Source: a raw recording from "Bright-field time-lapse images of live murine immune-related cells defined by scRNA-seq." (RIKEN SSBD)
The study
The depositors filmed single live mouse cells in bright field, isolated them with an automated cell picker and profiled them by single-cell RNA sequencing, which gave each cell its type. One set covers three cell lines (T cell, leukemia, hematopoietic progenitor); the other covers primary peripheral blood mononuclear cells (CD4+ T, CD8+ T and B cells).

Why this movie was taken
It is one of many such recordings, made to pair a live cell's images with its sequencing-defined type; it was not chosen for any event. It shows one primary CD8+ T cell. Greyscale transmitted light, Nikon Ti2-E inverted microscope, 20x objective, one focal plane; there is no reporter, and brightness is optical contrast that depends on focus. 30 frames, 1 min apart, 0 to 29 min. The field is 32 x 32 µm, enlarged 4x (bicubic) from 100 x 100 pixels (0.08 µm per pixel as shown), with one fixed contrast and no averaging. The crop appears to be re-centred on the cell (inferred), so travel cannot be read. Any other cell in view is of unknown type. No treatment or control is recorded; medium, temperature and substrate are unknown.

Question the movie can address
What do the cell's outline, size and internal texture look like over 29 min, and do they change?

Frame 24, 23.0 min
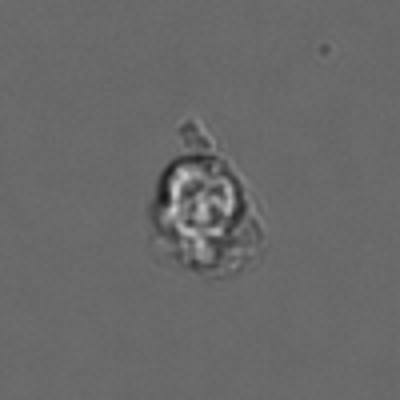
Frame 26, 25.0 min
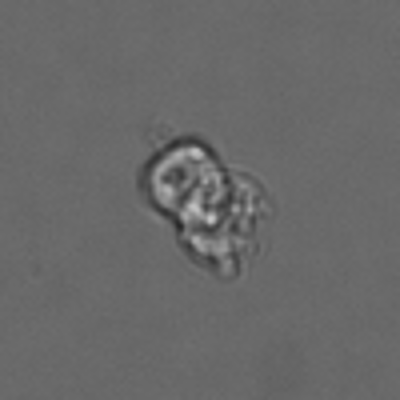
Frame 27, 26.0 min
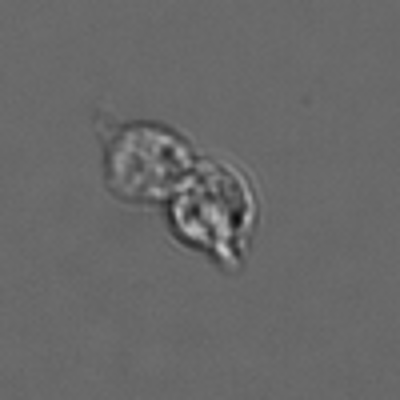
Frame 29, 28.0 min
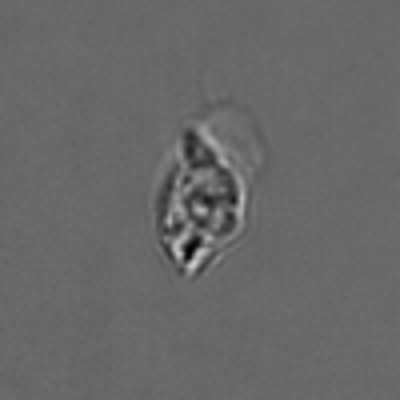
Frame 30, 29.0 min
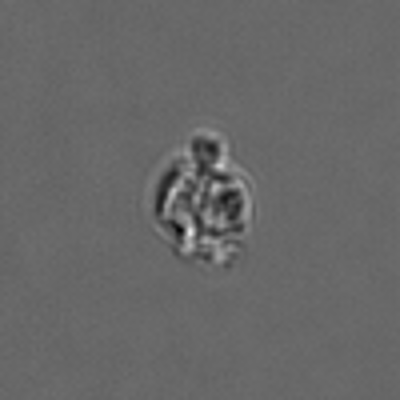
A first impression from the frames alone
The knob-bearing rear turns from a mottled lobe into a pale sac, then disappears, while the other lobe stays dense and motile. Frames: at 25-26 min the cell forms an hourglass whose rear lobe is still mottled. By 27 min the rear is a smooth, low-contrast sac and the front is a compact, strongly refractile ball. The sac is fainter at 28 min and out of view at 29 min. The whole change takes about three samples. Inference: the nucleus and cytoplasm were squeezed through a waist and an organelle-poor rear was abandoned, a form of self-emptying or cytoplast shedding. The background predicts nothing like this for a resting blood CD8+ T cell. A lysed ghost, a lobe lifted out of focus and a second cell are live alternatives. One puzzle is that the body is about 8 by 8 µm at 29 min, no smaller than before the supposed loss, although flattening could hide lost volume.

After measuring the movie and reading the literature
Fading "sac" is probably a double exposure
The T cell very probably does not empty and shed its rear: in the last nine or so frames the picture is an average of two exposures, so the same moving cell appears to show up twice while the older picture fades out.

The decisive test, looking at the raw tiles or uncropped plate, cannot be run here, and the record does not mention tiling. What follows is one event in one cell.

The first reader described the frames correctly. A knob-bearing body becomes pale between 25 and 28 min and is gone at 29 min, while a second body beside it stays dense. The biology read into it, a T cell squeezing its contents forward and abandoning an empty rear, does not hold.

The main evidence lies outside the cell. Noise in the empty background is steady through frames 1-21, then drops in all nine of frames 22-30. Its variance is 0.51-0.54 of normal in frames 24-28, where averaging two exposures equally predicts 0.50. The fall is alike at coarse and fine scales (0.52-0.61), so it is averaging and not blur; an earlier version of that test gave a contrary mid-band excess, in a run with debris in one patch. The fall enters from the bottom of the crop and later recovers from the bottom, as a fixed zone would look from a crop that follows a moving cell. No change in the cell can do this to empty medium.

Within such a zone a moving cell must appear twice and cross-fade. The second body is a faint overlapping shape from frame 21-22, well before the supposed emptying. It gains contrast while the knob-bearing body loses it (0.64, 0.48, 0.31 in frames 26-28). It seems, by eye, to carry its own rear knob in frames 28-30. Outline area peaks at 112 µm² and returns to 84 µm², within the earlier range of 73-92, which removes the puzzle of a cell that lost half of itself without shrinking.

Some points fit less well. Contrast follows the fitted weights only roughly (Spearman 0.75, with the order of exposures assumed). At frame 30 averaging persists, yet no old copy is visible. A real second cell inside the zone is therefore unlikely (about 6%) but not excluded.

Of five other movies, one shows a clear noise dip with a second outline (plate7_63, start), one a marginal case (plate4_3, last frame), and three neither. None shows a lobe being lost.

Averaging is shown; stitching is inferred. Microscopy mosaics are commonly blended in overlaps (PMC5504007, opened), and ghosting of moving objects is known in stitched video (PMC4732040, abstract). Nothing biological remains as new. A practical warning does: outline, size and texture in frames 21-30 should not be measured as one cell.

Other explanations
Self-emptying or cytoplast shedding by one cell (about 1%). For: hourglass look in frames 26-27. Against: cannot halve background noise; no area lost; second body present about five frames before the 'emptying'. 
A real second cell that meets the first inside the averaged zone (about 6%). For: two full-sized bodies; halo sign differs between them in places; knob on the second body is judged by eye. Against: a moving cell must be doubled in an averaged zone anyway; fading follows the noise dip. 
Lysed ghost (under 1%). Against: noise evidence; no debris release seen. 
Defocus or a lifted lobe as the sole cause (under 1%). For: halo sign changes at frames 24 and 29-30, perhaps a focus difference between exposures. Against: noise falls equally at coarse and fine scales and with a travelling gradient. 
Blur, resampling or compression (about 1%). Against: these remove fine scales selectively; here the fall is broad. 
Frame-wide temporal averaging (about 1%). Against: it would not give a gradient that moves and reverses within the crop.

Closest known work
PMC5504007 (MIST stitching tool; opened, passages only) is the nearest paper opened. Same: mosaics of overlapping tiles are joined by linear or non-linear blending, and it cites 'Mosaics of scenes with moving objects'. Differs: the passages read do not describe a doubled migrating cell. PMC4732040 (surveillance video stitching; abstract only): moving foregrounds cause ghosting; not microscopy. PMC11520405 (abstract only): immune cells move above 10 µm/min, so movement between tiles is plausible. PMC13105093 (neutrophil cytoplasts; abstract only): a real cytoplast process in another cell type. Left as new: nothing biological; only that this dataset contains such frames.

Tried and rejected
Area test for volume loss: outline grows then returns to its earlier range. Contrast against blend weight: only a rough match. Fitting blend weight from noise: the sign is ambiguous frame by frame, and planes fitted in unaffected frames are meaningless and not used. First corner-patch spectrum: contaminated by debris, replaced by a six-patch median. In plate4_3 frame 30 the corner-patch spectrum shows no clear reduction (0.85-1.04), so that case is called marginal. In plate7_63 a dark lower-right crescent persists in later frames without a noise dip, so only the extra outline of frame 1 is counted. Literature on T cell rear shedding: uropod biology and neutrophil cytoplasts only.

